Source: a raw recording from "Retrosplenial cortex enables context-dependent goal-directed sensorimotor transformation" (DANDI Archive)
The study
Thirsty head-fixed mice learn to lick for water within 1 s of a 3 ms single-whisker deflection, but only during one of two background noises, which alternate every 20 trials; licking after a 10 ms tone is always rewarded. The authors ask how context changes the flow of cortical activity from sensation to movement.

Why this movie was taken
It is one of many task recordings, not chosen for what it shows. Awake female RD041; left dorsal cortex through cleared skull. GCaMP6f in layer 2/3 excitatory neurons (line inferred): brighter means more population calcium, but blood volume also alters brightness. One widefield dF/F panel, -1% black to +3% white, each pixel's 25th percentile subtracted; single cells unresolved. Anterior right, lateral up, midline along the bottom; the top right corner is outside the brain. Pixels 27.8 µm, enlarged 2x. Imaged at 100 Hz, 15 frames averaged (0.15 s per frame), 0-29.85 s; no haemodynamic, motion or bleaching correction applied here. Brown noise, whisker rewarded. Whisker deflection 2.9 s; no-stimulus trials 12.5 and 22.7 s; no lick response in any; other movements unlisted.

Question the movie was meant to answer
Does cortical brightness change around the whisker deflection, the no-stimulus trials or between them, and if so where and when?

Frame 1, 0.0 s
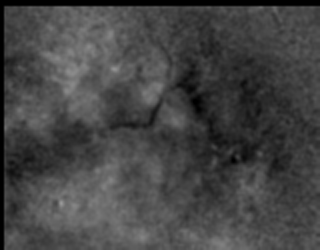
Across the left dorsal cortex, layer 2/3 excitatory neurons probably carry GCaMP6f, so each patch reports the summed calcium of many cells and their processes. Visual and retrosplenial areas lie toward the back, whisker somatosensory cortex lies laterally, and motor areas occupy the front. In mice generally, a whisker deflection travels through brainstem and thalamus to the contralateral barrel cortex within tens of milliseconds, then to secondary somatosensory and whisker motor cortex. Whether it goes on to recruit licking-related frontal cortex depends on learning and context. Here the brown noise says that the whisker is rewarded, and the deflection at 2.9 s will test how far that signal spreads, with the no-stimulus trials as controls.

No stimulus has arrived yet, and the cortex is in a low, uneven spontaneous state. Posterolateral and posteromedial cortex sit modestly above their own low baselines, while a broad frontolateral territory is near or slightly below its baseline, so the regions are not rising together. The thin, branching dark lines are probably surface vessels, where haemoglobin absorbs light, and the broader dark bands may also be partly vascular. A single frame cannot separate ongoing neuronal activity from slow blood-volume differences.

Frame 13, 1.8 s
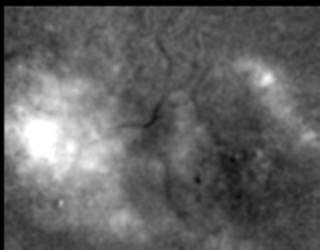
The cortex is generating its own activity before any stimulus, as brief regional events rather than one uniform rise. Several central patches, probably limb somatosensory and neighbouring parietal areas, light up by 0.3 s, just after flicker at the brain's edge suggests a slight displacement, and have largely faded by 0.6 s. A posterolateral patch, probably auditory cortex, brightens at 1.2 to 1.4 s. Another patch, between limb and mouth cortex, appears at 1.4 s, reaches medially and is weaker by 1.8 s. Posterior cortex, probably visual, stays moderately active until it surges past +3% by 1.8 s, while an anterolateral strip also strengthens and medial frontal cortex stays low.

Events confined to such separate patches suit synchronous local firing read out by GCaMP6f. Their speed alone would not show it, because blood or movement can change brightness as quickly, though usually over much of the field at once. An unlisted movement or arousal shift could drive the late surge, as could internally generated activity. The posterior dark band seen at the start brightened within 0.3 s, so it was not a fixed vessel shadow and was probably low activity. Any whisker response must therefore stand out against spontaneous events this large.

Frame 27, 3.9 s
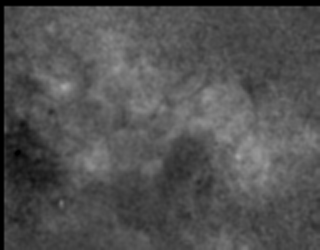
Several regions become active around the whisker deflection, but the pattern is broader than a focal whisker response and may start before it. The earlier posterior surge has collapsed by 2.5 s, and much of the cortex brightens weakly again at 2.7 s. In the 2.9 s bin, which spans the stimulus, limb-area and visual cortex and an anterolateral focus rise together, with slight flicker at the brain's edge, so a movement may contribute. Barrel cortex gains about 1% between 2.7 and 3.0 s, mostly within this broad rise.

At 3.0 to 3.1 s a compact posterolateral patch passes +3%. It lies over probable auditory cortex rather than barrel cortex, and the rise extends forward into secondary whisker somatosensory cortex. In other trained mice a deflection first excites two focal sites, primary and secondary whisker cortex [PMC8285666]. The secondary-area rise therefore fits a whisker response, whereas the auditory part could reflect sound, movement or spontaneous activity. The same patch was active at 2.5 s, though more weakly, so one trial cannot prove the response is evoked.

The patch fades by 3.6 s. By 3.9 s central and frontal cortex are only modestly brighter, with no strong frontal wave, consistent with the missing lick but not explaining it. Posterior cortex falls below its baseline, from reduced firing or blood volume lagging the surge, and the anterolateral strip also fades.

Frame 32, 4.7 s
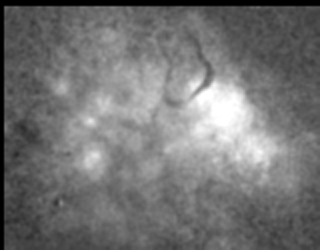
Frontolateral cortex, over the tongue and jaw sensory and motor areas, now becomes strongly active, after a sequence that began farther back. Several compact posterior patches, plausibly higher visual and the rear of barrel cortex, strengthen at 4.1 s, and activity extends through central cortex by 4.3 s. A small anterior focus appears at 4.5 s, then a much larger territory passes +3% at 4.7 s as the posterior patches weaken. Recruitment may be passing along corticocortical or thalamic loops, though areas activated in turn by a common drive would look the same.

The modest frontal activity of 3.9 s had faded by 4.2 s, so this is a fresh event. It peaks about 1.8 s after the deflection, beyond the 1 s response window, too late for a direct whisker response. No lick was detected, but a smaller tongue, jaw or other facial movement, arousal, or spontaneous activity could drive it. The brain's edge shows no flicker here, so a vigorous body movement is less likely. A jump within 0.15 s that stays confined to one territory suits synchronous local firing better than blood volume. The dark curved vessel beside it stands out more, either because surrounding neurons brighten or because it dilates or shifts.

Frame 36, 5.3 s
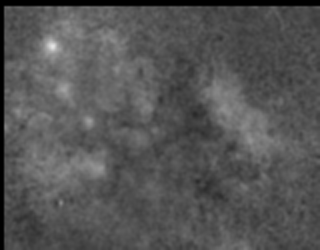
The frontolateral tongue and jaw burst ends almost as abruptly as it began. Its core is still strong at 4.8 s, when activity has also spread to patches on its medial and posterior side. By 5.0 s the core has collapsed, those neighbouring patches linger, and they too fade by 5.3 s. So brief an event suits a synchronous volley that stops, with GCaMP6f clearing over a few hundred milliseconds. A short movement or spontaneous burst remains plausible.

The tissue just behind the burst then falls near or slightly below baseline, from reduced firing, local inhibition, or incoming blood absorbing light. An oblique strip along the frontolateral edge stays modestly active.

The curved vessel loses its contrast by 5.0 s as the burst collapses, which favours brightening of neurons around it over dilation, usually slower to reverse; brief motion is still possible.

Posterior cortex keeps its own rhythm: several compact foci persist or weaken, and a new posterolateral focus appears at 5.3 s, so regions are again active separately.

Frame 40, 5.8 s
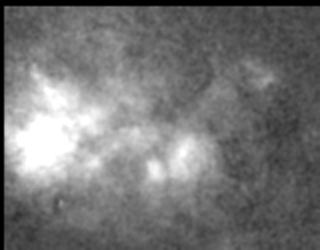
Activity now moves from frontolateral to limb and posterior cortex, the reverse of the sequence before 4.7 s. The fading frontolateral strip gives way by 5.4 s to renewed activity just medial to it. A compact central patch, plausibly limb sensorimotor cortex, strengthens by 5.6 s and gains a smaller neighbour by 5.7 s. Posterior cortex, probably visual and adjoining association areas, ignites from a compact focus in that same 5.7 s frame and broadly passes +3% by 5.8 s, while the central pair persists. Limb cortex therefore leads visual cortex by one frame at most.

This surge comes almost 3 s after the deflection and resembles the one at 1.8 s, so it is not a direct whisker response. A body movement could engage limb cortex, with movement or arousal signals reaching visual cortex almost at once; spontaneous activity remains possible.

Long vessels stand out from 5.4 to 5.7 s, even across weakly active tissue, and the brain's edge flickers strongly at 5.6 to 5.7 s. Together these suggest slight brain displacement just as limb and visual cortex rise, which strengthens the case for a movement but does not itself explain so regional a surge.

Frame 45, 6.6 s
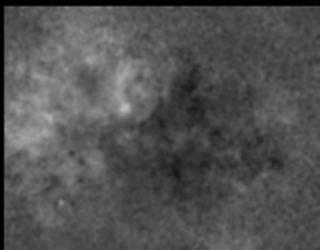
The posterior surge winds down over about half a second, and a broad quiet state then takes over central sensorimotor cortex. At 6.0 s the visual core is already shrinking while weaker activity fills the central and lateral cortex around it; by 6.2 s both it and the limb-area pair are fading. The staggered decline suits firing that subsides region by region, with GCaMP6f decay smoothing it. A small anterolateral focus, perhaps orofacial cortex, peaks at 6.0 s and fades by 6.3 s, when a brief focus appears behind the tongue and jaw area, so local bursts continue within the decline.

Between 6.5 and 6.6 s central cortex drops below its baseline, while barrel cortex keeps a compact active focus beside a curved border. Barrel activity can thus stand out with no whisker deflection. Such a fast, regionally bounded drop suits a shared pause in firing, perhaps from lost drive or local inhibition, though blood arriving after the surge could deepen it. With no stimulus at this time, this is probably spontaneous or movement-related.

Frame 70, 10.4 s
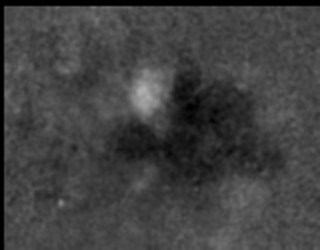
The cortex keeps cycling through regional activity with no scheduled stimulus, including a frontolateral burst and another limb and visual event. By 7.2 s an active band runs from probable auditory into lateral sensory cortex, while posteromedial and frontal sensorimotor cortex sit below baseline. Activity extends forward, and tongue and jaw cortex bursts at 8.2 s and has mostly faded by 8.4 s. A lateral sensory patch between barrel and mouth areas follows at 8.6 s, and frontolateral cortex is active again at 9.3 s. Cortical loops or a shared drive could produce this forward shift. At 9.4 to 9.6 s limb-area and visual cortex and the anterolateral focus rise together, as they did near 2.9 and 5.8 s, while vessel edges shift slightly, so a movement is likely.

By 10.2 s frontolateral cortex has fallen to about -1%, leaving one compact active patch in lateral sensory cortex against its sharp edge at 10.4 s. Much of this territory was also low at 6.6 s, so its neurons probably gain and lose drive together. Local inhibition could sharpen the border, and blood volume lagging the activity could deepen the drop. Each pixel is below its 25th percentile a quarter of the time, so a dip alone does not show inhibition.

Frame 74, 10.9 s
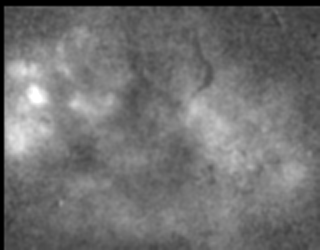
Central and frontal sensorimotor cortex switches from a shared low state to activity within half a second, 1.6 s before the next no-stimulus trial. The sensory patch weakens at 10.5 s as the low territory shrinks from its posterior side. By 10.7 s activity appears in posterolateral cortex and in a separate central patch, plausibly limb or trunk cortex. It then advances along two routes: forward through central cortex at 10.8 s into the formerly low frontolateral territory by 10.9 s, and backward into posterior, probably visual, foci that pass +3%.

This ordered filling resembles the travelling transitions from low to high activity reported in quiet mice, where recurrent excitation recruits neighbouring tissue. Staggered thalamic or arousal drive, or an unlisted movement, could look the same. The dip's rapid, front-like reversal favours a pause in firing over lagging blood volume as its main cause. The curved vessel reappears as its surroundings brighten, though slight motion could contribute.

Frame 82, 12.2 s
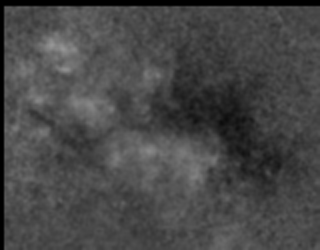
Frontolateral sensorimotor cortex, over tongue and jaw areas, fires a second, stronger burst and then drops back into its low state, so the active period begun at 10.7 s lasts little more than a second. Posterior, probably visual, activity shrinks to a small focus from 11.4 s as the frontolateral core peaks at 11.6 s. The core is still strong at 11.7 s, with activity reaching medially, but it has collapsed by 12.0 s, when posterior cortex also lies below baseline. A compact patch in lateral sensory cortex, between barrel and mouth areas, instead peaks at 12.0 s and fades by 12.2 s, as neighbouring medial cortex strengthens.

The collapse within 0.3 s suits firing stopping, through lost excitation or recruited inhibition. The further drop by 12.2 s could be calcium clearing or lagging blood. The low territory only partly overlaps that at 10.4 s, so the same cells need not pause together each time. The no-stimulus trial at 12.5 s will probably begin from this low frontolateral state, and a rebound there would not imply a response.

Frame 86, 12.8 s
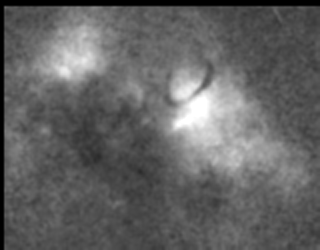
Frontolateral tongue and jaw cortex rebounds from its low state into another strong burst as the no-stimulus trial at 12.5 s passes. Medial central cortex, bordering the low territory, concentrates into a focus at 12.3 s, before the trial. Activity then enters the low zone from that side in the 12.4 s frame, whose averaging window spans 12.5 s, spreads by 12.6 s, and passes +3% at its core by 12.8 s while reaching farther forward. Recurrent excitation crossing the border would explain this order, as would staggered thalamic drive or a movement. With no stimulus delivered, it is probably internally generated or movement-related.

Posteromedial activity meanwhile peaks around 12.3 to 12.4 s and fades, leaving central cortex low behind the burst.

The posterolateral patch, probably auditory cortex, strengthens at 12.6 to 12.8 s at almost the same site as after the deflection but without one, weakening the evoked reading of 3.0 s again.

The curved vessel reappears only as its surroundings brighten, which here favours neuronal contrast over motion.

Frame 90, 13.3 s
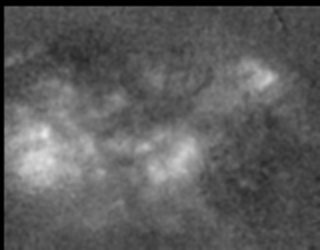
Activity passes from the frontolateral burst to limb and then visual cortex, nearly repeating the 5.4 to 5.8 s sequence and making a body movement the likelier common cause. The burst and the posterolateral patch both weaken by 12.9 s. At 13.1 s two central territories, plausibly forelimb and hindlimb sensorimotor cortex, take over; they peak at 13.2 s and weaken by 13.3 s. Posterior, probably visual, cortex is low until 13.1 s, then rises over the next two frames. A small anterolateral focus, perhaps orofacial sensorimotor cortex, rises with them from 13.1 s, completing the combination seen at 5.8 to 6.0 and 9.4 to 9.6 s.

Long vessels gain paired light and dark edges at 13.1 s, even across weakly active tissue, and the brain's edge flickers, which suggests slight displacement just as limb cortex activates. Limb commands or sensory feedback could drive that activity, with movement or arousal signals then reaching visual cortex, though spontaneous propagation remains possible.

Posterolateral cortex falls below baseline. All this follows a no-stimulus trial, so it cannot be whisker-evoked.

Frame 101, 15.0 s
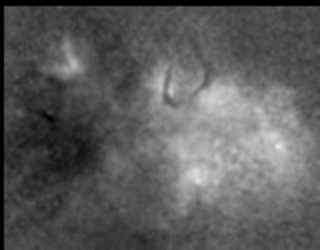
Activity shifts from the back of the cortex to the front, and this time the frontal side builds slowly and recruits much more tissue. Posterior, probably visual, cortex winds down from 13.3 to 14.1 s while a separate posterolateral patch, near the border of auditory and visual cortex, peaks at 14.0 to 14.1 s. Frontal cortex brightens weakly from about 14.0 s, strengthens by 14.7 s alongside a small central focus, and at 15.0 s forms one broad active territory from tongue and jaw cortex to medial frontal cortex, which rises to about +1%, as it did at 10.9 s. A gradual build-up suits growing recurrent excitation or rising arousal or motor drive more than one brief volley; with no stimulus due, it is probably internally generated or movement-related.

Posterior cortex meanwhile sinks to about -1% by 14.7 s, over much of the surge's footprint. That delay of more than 1 s suits blood-volume lag, but the partial recovery by 15.0 s suggests reduced firing contributes. Local inhibition or lost drive could cause it.

Vessels stand out within the active territory while the brain's edge stays still, so brighter neurons around them are a likelier cause than movement.

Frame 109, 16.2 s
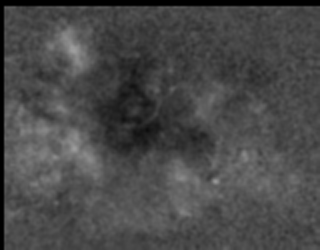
Frontal activity ends in stages with one brief revival, and central sensorimotor cortex then drops abruptly into a low state. By 15.2 s activity has left the medial edge of the frontal territory and concentrated in frontolateral and anterior foci. The anterior focus weakens by 15.5 s while activity spreads backward to the lateral cortex between mouth and barrel areas, and posterior, probably visual, cortex recovers. These fade as a medial central patch, plausibly hindlimb cortex, brightens at 15.8 s. At 15.9 s frontolateral, limb-area and posterolateral cortex, probably auditory, flare together. The brain's edge stays still, so this gives less sign of body movement than the event at 13.1 s, and a cortical wave or shared drive fits.

Between 15.8 and 16.1 s central cortex, including barrel cortex, falls to about -1%, while the posterolateral patch outlasts the flare and weakens by 16.2 s. The drop's speed suits lost excitation or local inhibition. It is also deepest behind the strongest frontal activity, so delayed blood from that burst is unlikely to be the main cause, though it may contribute. The posterolateral patch was also active at 15.0 s, so its repeated, stimulus-free bursts make the 3.0 s response harder to call evoked.

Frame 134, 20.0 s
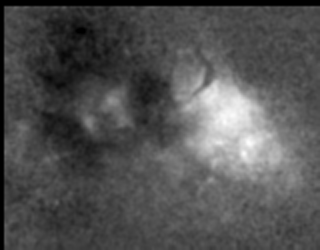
A movement-like event passes from frontolateral to limb and visual cortex, and activity later returns to frontolateral cortex by way of auditory and central areas, all without a stimulus. Frontolateral cortex brightens at 16.4 s. At 16.5 to 16.6 s the brain's edge flickers and limb-area cortex rises; posterior, probably visual, cortex surges to 16.8 s and the anterolateral focus follows at 17.0 s. This repeats the 13.1 s combination. By 17.4 s one lateral sensory patch, between barrel and mouth areas, stands against a broad frontal low.

Probable auditory cortex then builds from 18.1 s and passes +3% at 18.9 s, as central limb areas brighten. The lateral sensory patch passes +3% at 19.1 s, and central and frontolateral cortex fills by 19.4 s. By 20.0 s activity concentrates in a tongue and jaw core near +3% while tissue behind it falls, leaving a small active island. Recurrent excitation with local inhibition could do this, as could a shifting motor or thalamic drive.

Posterior cortex falls below -1% at 18.0 s, centred where it surged 1.2 s earlier, and auditory cortex drops to about -0.6% by 20.0 s. The match in place suits lagging blood volume, though reduced firing probably contributes.

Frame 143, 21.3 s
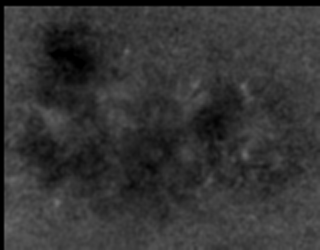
Frontolateral tongue and jaw cortex ends its burst and hands activity on, then most of the cortex goes quiet. The burst peaks near 20.1 s and has collapsed to weak activity by 20.4 s. By then a medial central patch, plausibly limb sensorimotor cortex, is strongly active, alongside posterior, probably visual, foci and an anterolateral one. The brain's edge flickers at 20.2 to 20.4 s. This is the same combination as at 5.8, 9.5, 13.2 and 16.8 s, so a recurring movement fits well, though an internal wave is not excluded.

The limb patch fades by 20.7 s, and the remaining activity dwindles more slowly. A dip opens inside the burst's footprint at 21.0 s and is broader and deeper by 21.3 s. That delay of about 1 s suits lagging blood volume. The limb patch's own site is less dark than its surroundings, however, and central and posteromedial cortex darken too, so reduced firing probably contributes.

Posterolateral cortex stays low in a disc matching its own 18.9 s burst. It may be receiving less drive than its neighbours, or blood delivered after that burst may be dimming it.

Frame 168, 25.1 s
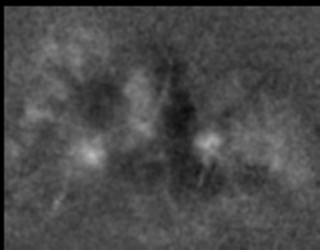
Frontolateral and central sensorimotor cortex passes through its broadest low state so far, soon after another movement-like event, and the no-stimulus trial at 22.7 s explains neither. A lateral sensory patch, between barrel and mouth areas, starts weakly against a low centre at 21.9 s and becomes strong and compact at 22.2 s. Activity spreads into central cortex by 22.4 s, and barrel cortex with its secondary neighbour is active at 22.5 s. Central limb-area activity persists across the trial to 22.9 s, then drops abruptly by 23.1 s.

Tongue and jaw cortex brightens modestly at 23.4 to 23.6 s. Limb cortex follows at 23.7 s as the brain's edge flickers, then a medial band reaching visual cortex and the anterolateral focus, near +2% at 23.9 s. A movement again fits this order, as would shared internal drive.

By 24.4 s the low state reaches -1% or below across about a fifth of the field, mostly outside that band. Vessels within it stay less dark, and by 25.1 s it shrinks to a strip. Both favour a pause in firing over blood volume alone, although earlier activity may add delayed blood. Compact limb-area and posterior foci then return alongside weaker frontal activity, so regions recover separately.

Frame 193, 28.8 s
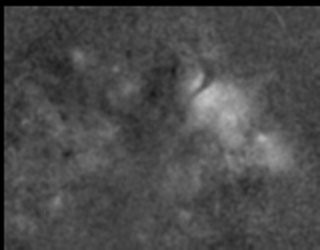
Frontolateral sensorimotor cortex swings through three active periods separated by two deep low states, all more than 2.5 s after the last scheduled trial. The limb focus weakens by 25.6 s as a lateral sensory patch, between barrel and mouth areas, ignites beside the curved vessel. By 26.1 to 26.4 s a broad territory reaching far forward is active alongside probable auditory cortex, but the burst collapses by 26.6 s. By 27.3 to 27.4 s the broadest low state yet covers frontolateral and much of posterior cortex.

The lateral patch alone reignites at 27.6 s. Barrel, limb-area and frontal cortex then brighten together at 27.9 s while visual cortex stays below -1%, and by 28.2 to 28.4 s frontolateral cortex is again near -1%. A compact tongue and jaw core and an anterior focus return at 28.5 s and persist at 28.8 s.

Such rapid reversals suit firing that pauses and restarts, through recurrent excitation and inhibition or movement-related drive, though the brain's edge stays nearly still throughout. The vessel looks dark among active tissue but pale within the lows, as expected if the surrounding neurons swing more than the vessel. Delayed blood may still deepen the first low, about 1 s after the burst.

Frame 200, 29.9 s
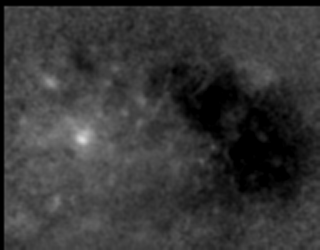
Frontolateral sensorimotor cortex ends its burst by dropping into another deep low state, while activity moves to the back of the brain. The core and anterior focus weaken together at 29.1 s and are stronger again by 29.4 s, so they probably share drive. Both have largely faded by 29.6 s, and by 29.9 s tissue across and around their footprint lies below -1%. So fast a fall suits firing stopping, through lost excitation or local inhibition. Blood arriving about 1 s after the 28.9 s peak matches the place too and may deepen it.

Central and posterior cortex fills diffusely by 29.6 s, then concentrates into one compact, probably visual, focus at 29.9 s. A lateral edge of frontal cortex stays weakly active, so the low state is regional.

With nothing scheduled since 22.7 s, this is internally generated or movement-related. Swings this large recur throughout, so one deflection cannot establish a whisker response; many aligned trials with movement and blood corrections could.

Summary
Layer 2/3 excitatory neurons across the left dorsal cortex cycled between regional bursts and low states for 30 s, with or without a scheduled stimulus. GCaMP6f reports their summed calcium. Two patterns recurred. Frontolateral cortex, over tongue and jaw sensory and motor areas, burst at 4.7, 8.2, 9.3, 11.0, 11.6, 12.8, 15.0, 20.1, 26.4, 27.9 and 28.9 s, and fell low at 10.2, 12.2, 21.9, 24.4, 27.4, 28.4 and 29.9 s. Limb-area cortex, visual cortex and an anterolateral focus rose together near 2.9, 5.8, 9.5, 13.2, 16.7, 20.4 and 23.8 s. All but the 9.5 s event came with flicker at the brain's edge, and there vessels shifted slightly, so movement probably drives this pattern. Frontolateral bursts showed no consistent link to such flicker.

Bursts confined to one region that rise or collapse within 0.3 s suit synchronous firing, which recurrent excitation could start and inhibition or lost drive could end. Speed alone is not proof: in a calcium-insensitive control mouse, brightness changes as fast, but mostly across the whole field, and vessels darken with dark tissue. Here vessels look pale inside low states, so neurons probably swing more than blood does. Unlisted small movements or arousal may still drive many events.

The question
Partly. Brightness clearly changes throughout, but this movie does not tie any change to a stimulus. In the 2.9 s bin, limb-area, visual and anterolateral cortex rise in the same movement-like pattern seen without stimuli, after a weak rise at 2.7 s. At 3.0 to 3.1 s a posterolateral patch exceeds +3% and fades by 3.6 s. It lies over probable auditory cortex and extends into secondary whisker cortex; barrel cortex gains about 1%, mostly within the broad rise. The timing and secondary-area rise suit a whisker response, but the patch was active at 2.5 s and burst without a deflection at 12.6-12.8, 15.9, 18.9 and 26.1 s. The 4.7 s frontolateral burst is too late for a direct response. Around the 12.5 s no-stimulus trial, a limb-area focus at 12.3 s precedes frontolateral recruitment, which begins in the frame spanning the trial and passes +3% by 12.8 s. Around 22.7 s, central activity persists from 22.5 to 22.9 s and drops by 23.1 s. Between trials, swings are equally large (5.8, 18.9, 20.1, 27.3 s).

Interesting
1. Frontolateral tongue and jaw cortex tends to burst and fall silent as a territory: the lows at 12.2 and 29.9 s overlap about 60 to 70% of the 20.0 s burst core, against 20% by chance, though two lows can differ from each other. Its neurons may share recurrent or thalamic drive, or drive linked to small mouth movements. I am fairly confident of the overlap, less of the cause. Thalamic silencing with local electrical recording and jaw video would test it.

2. Limb, visual and anterolateral cortex rise together seven times, six with flicker at the brain's edge; around that flicker they rise by about 1% while frontolateral and auditory cortex do not. Frontolateral activity often comes just before, and limb cortex leads visual cortex by a frame at most. A body movement with sensory feedback and arousal is the likeliest cause, because the same mouse shows a similar limb and visual pattern when it licks in another recording. Confidence is fairly high for the link, moderate for cause. Face and limb video would separate movement from an internal wave.

3. Some dips follow bursts at the same site by about 1 s (posterior cortex, 16.8 to 18.0 s; frontolateral cortex, 20.1 to 21.3 s). In other mice, negative non-calcium signals appear in visual cortex about 1 s after a visual stimulus [PMC8285666]. Averaged over all strong bursts here, however, brightness returns only to its usual level after 1 s, so such dips are not a rule, and reduced firing is an equal candidate. Confidence in a blood contribution is low to moderate. Interleaved calcium-independent (isosbestic) or reflectance imaging, with electrical recording, would test it.

